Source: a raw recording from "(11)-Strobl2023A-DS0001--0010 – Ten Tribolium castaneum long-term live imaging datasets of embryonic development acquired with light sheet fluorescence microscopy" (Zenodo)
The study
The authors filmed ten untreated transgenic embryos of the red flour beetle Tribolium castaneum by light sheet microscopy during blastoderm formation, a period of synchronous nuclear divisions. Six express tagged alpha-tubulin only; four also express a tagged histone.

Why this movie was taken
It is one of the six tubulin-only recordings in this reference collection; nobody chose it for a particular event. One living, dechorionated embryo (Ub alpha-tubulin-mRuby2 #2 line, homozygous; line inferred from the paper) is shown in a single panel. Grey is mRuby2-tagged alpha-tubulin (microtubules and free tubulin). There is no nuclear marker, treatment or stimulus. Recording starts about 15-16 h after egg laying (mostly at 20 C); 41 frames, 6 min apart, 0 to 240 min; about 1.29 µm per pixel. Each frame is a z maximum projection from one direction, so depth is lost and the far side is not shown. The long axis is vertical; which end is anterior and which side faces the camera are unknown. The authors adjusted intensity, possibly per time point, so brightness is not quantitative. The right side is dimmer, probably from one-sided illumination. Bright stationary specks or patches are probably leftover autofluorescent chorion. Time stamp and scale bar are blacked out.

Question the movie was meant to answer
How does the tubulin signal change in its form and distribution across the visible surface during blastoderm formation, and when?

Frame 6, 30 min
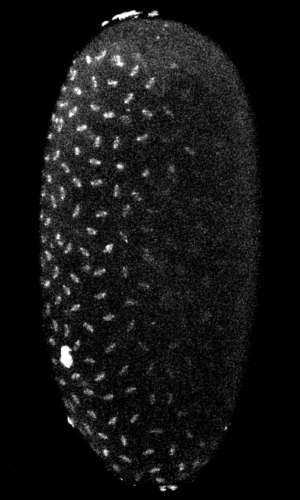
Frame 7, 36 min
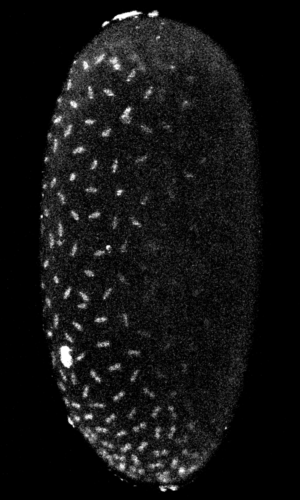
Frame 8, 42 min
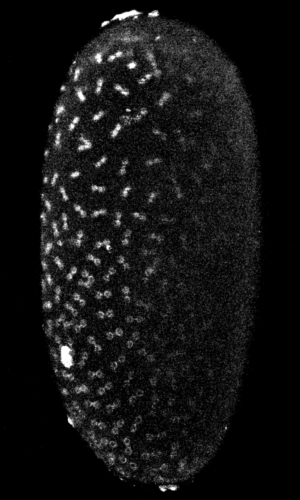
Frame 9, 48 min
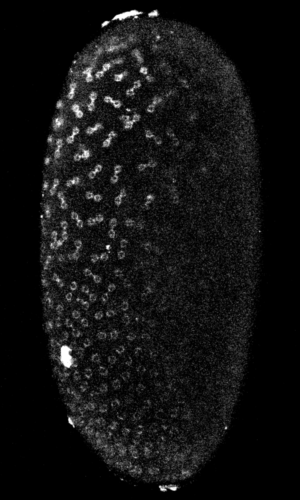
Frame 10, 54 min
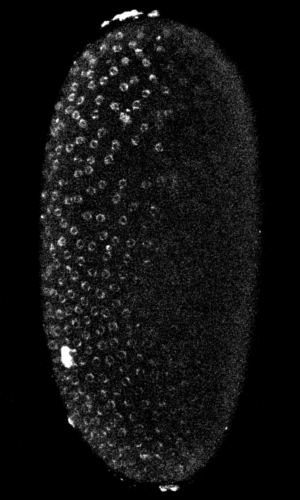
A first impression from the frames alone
The mitotic surge runs toward one pole only, the one that exits mitosis first, and weakens when the simple exit gradient is lost. Seen: at 36 min the spindle array slides toward the leading pole, crowding it and thinning the lagging cap. It then returns, goes forward again and drifts back. The second mitosis repeats the direction. The third, where exit was no longer a simple sweep, moved the array only weakly. Known: Drosophila nuclei make a damped excursion after the mitotic wave (PMC8641897), toward the poles. Inference: a difference in cortical contractility between regions that have and have not left mitosis may pull the cortex toward the earlier region. A flatter or multi-origin phase pattern would then produce little flow without the cortex stiffening. This is a testable alternative to the crowding explanation in the notes.

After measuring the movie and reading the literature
Beetle egg nuclei slosh lengthwise during mitosis
In one beetle egg, two of three division rounds sent the visible sheet of nuclei sliding up to about 60 micrometres toward the end that finished dividing first and back again; three sister eggs also slosh, but not one-way, and what drives it was not tested.

No test of cause was possible: there is no myosin marker, perturbation or view of the far side, and frames are 6 min apart. The one indirect test, flow size against exit-time spread, came out against the first reader's explanation as a complete account.

The movement itself is real. In this egg the layer of nuclei slides up to 49 px (63 um) toward the bottom pole between 30 and 36 min, crowding it and thinning the other cap. It recoils by 32 px, goes forward by 20, and drifts back by about 25 then 12. Mitosis 2 goes forward 24, pauses, goes forward 39 and returns. Mitosis 3 moves 6 then 12 px without a clear return. In mitoses 1 and 2 the bottom exits first; in mitosis 3 there is no order. The first surge begins with metaphase-like spindles, after a smaller backward movement.

Across four embryos, forward-and-return movement is clear in 7 of 11 mitoses, at least once per embryo; two same-way pulses appear in only 4, and one-way flow of the whole face toward the early pole in only 2, both here. DS0002 spreads toward both early poles. Direction matches exit order in 5 of 6 decidable mitoses, but leading end and egg pole are confounded. The exception is DS0006, which moves 14 px toward its early-exit top and then 22 px away.

Size is less well explained. DS0002 mitosis 3 has the longest exit spread, about 29 min, and moves at most 6 px. Overall, size does not follow spread (rho -0.07) and tends to fall with density (rho -0.60, p 0.05, non-independent mitoses). Among sparse embryos spread and size do loosely rise together, which favours the reader; sparse DS0004 moves little, which speaks against density alone.

Could processing have made it? Projection loses depth and foreshortens the rim, and display scaling affects brightness, but neither moves spindles in mid-face while the outline stays fixed. Sampling can hide or merge reversals, so pulse counts are minimal. Single-band match scores can be reached by chance; the surges rest on whole profiles repeated over windows. Exit times are less secure, because nuclei cross the bands.

The closest opened work is Drosophila: axial displacements after metaphase and anaphase (PMC3813724), and a damped poleward-and-back wave with the same proposed pulling mechanism (PMC8641897). The record does not mention the movement; the source paper was not found. What is left is a beetle case of a known behaviour, unusually large and one-sided in one embryo.

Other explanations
1. First reader's cause: contractility difference pulls toward the exited region, and a flatter phase pattern alone explains weak late flow. For: direction agrees in 5 of 6 decidable mitoses, and low-density groups trend the right way. Against: DS0002 mitosis 3 has the longest exit spread (203-232 min) yet moves at most 6 px; DS0006 mitosis 1 moves 14 px toward its early-exit top, then 22 px away; in main the surge begins before visible exit. As the complete account 10%; as one contributor 50%; no force measured.
2. Density/crowding or stiffening. For: negative trend with density. Against: DS0004 mitosis 1 has the lowest density (14.9) and moves only 11-13 px, while main at 18.2 moves 49; DS0004 stays near 10 px in all three mitoses. Contributor 55%.
3. Passive push from spindle elongation. For: a second pulse falls in anaphase/telophase. Against: the first pulse occurs with short spindles. Contributor 25%; untested.
4. Measurement artefact (stage drift, rotation, matching to the wrong neighbour, projection). Outline is fixed; profiles are smooth; crowding at 36 min is visible directly. Under 3% for the main surges, higher for single weak bands.
5. Amplitude special to this embryo, from mounting, light or health. Main's 49 and 39 px exceed every sister value (at most 22). Cannot be excluded: 15%.

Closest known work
NEAREST: PMC3813724 (opened in passages): in Drosophila, collective long-axis displacements follow both metaphase and anaphase onset, a 'breathing mode' of the whole embryo. Same: axial, collective, more than one displacement per mitosis. Differs: fly, fronts from both poles.
PMC8641897 (opened in passages): Drosophila NC11-14, nuclei go poleward after metaphase and partly return, a damped standing wave peaking at 8 um/min in interphase 13; it proposes that older, pole-side actomyosin borders pull the metaphase region, essentially the first reader's mechanism. Differs: fly, both poles, one period.
PMC9259616 (abstract only): cricket nuclear speed and cycle length vary with local density; not a yo-yo.
PMC6047830 (listing only, not opened): Tribolium morphogenesis; not assessed for this.
LEFT AS NEW, as far as these searches go: the movement in Tribolium, and its large one-sided amplitude in one embryo.

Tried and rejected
Chorion-patch centroids as a drift check: threshold-dependent, replaced by the egg outline. Texture-ratio phase curves: too noisy for exit order, replaced by prominence of the brightest objects per band. Main steps at 0-18 min: poor scores, not used. First narrow search range (to 42 px) clipped the 30->36 surge; widened to 66 px. My earlier draft's 'twice per division round' as a general statement: withdrawn, 4 of 11. DS0001 and DS0003 would not open.

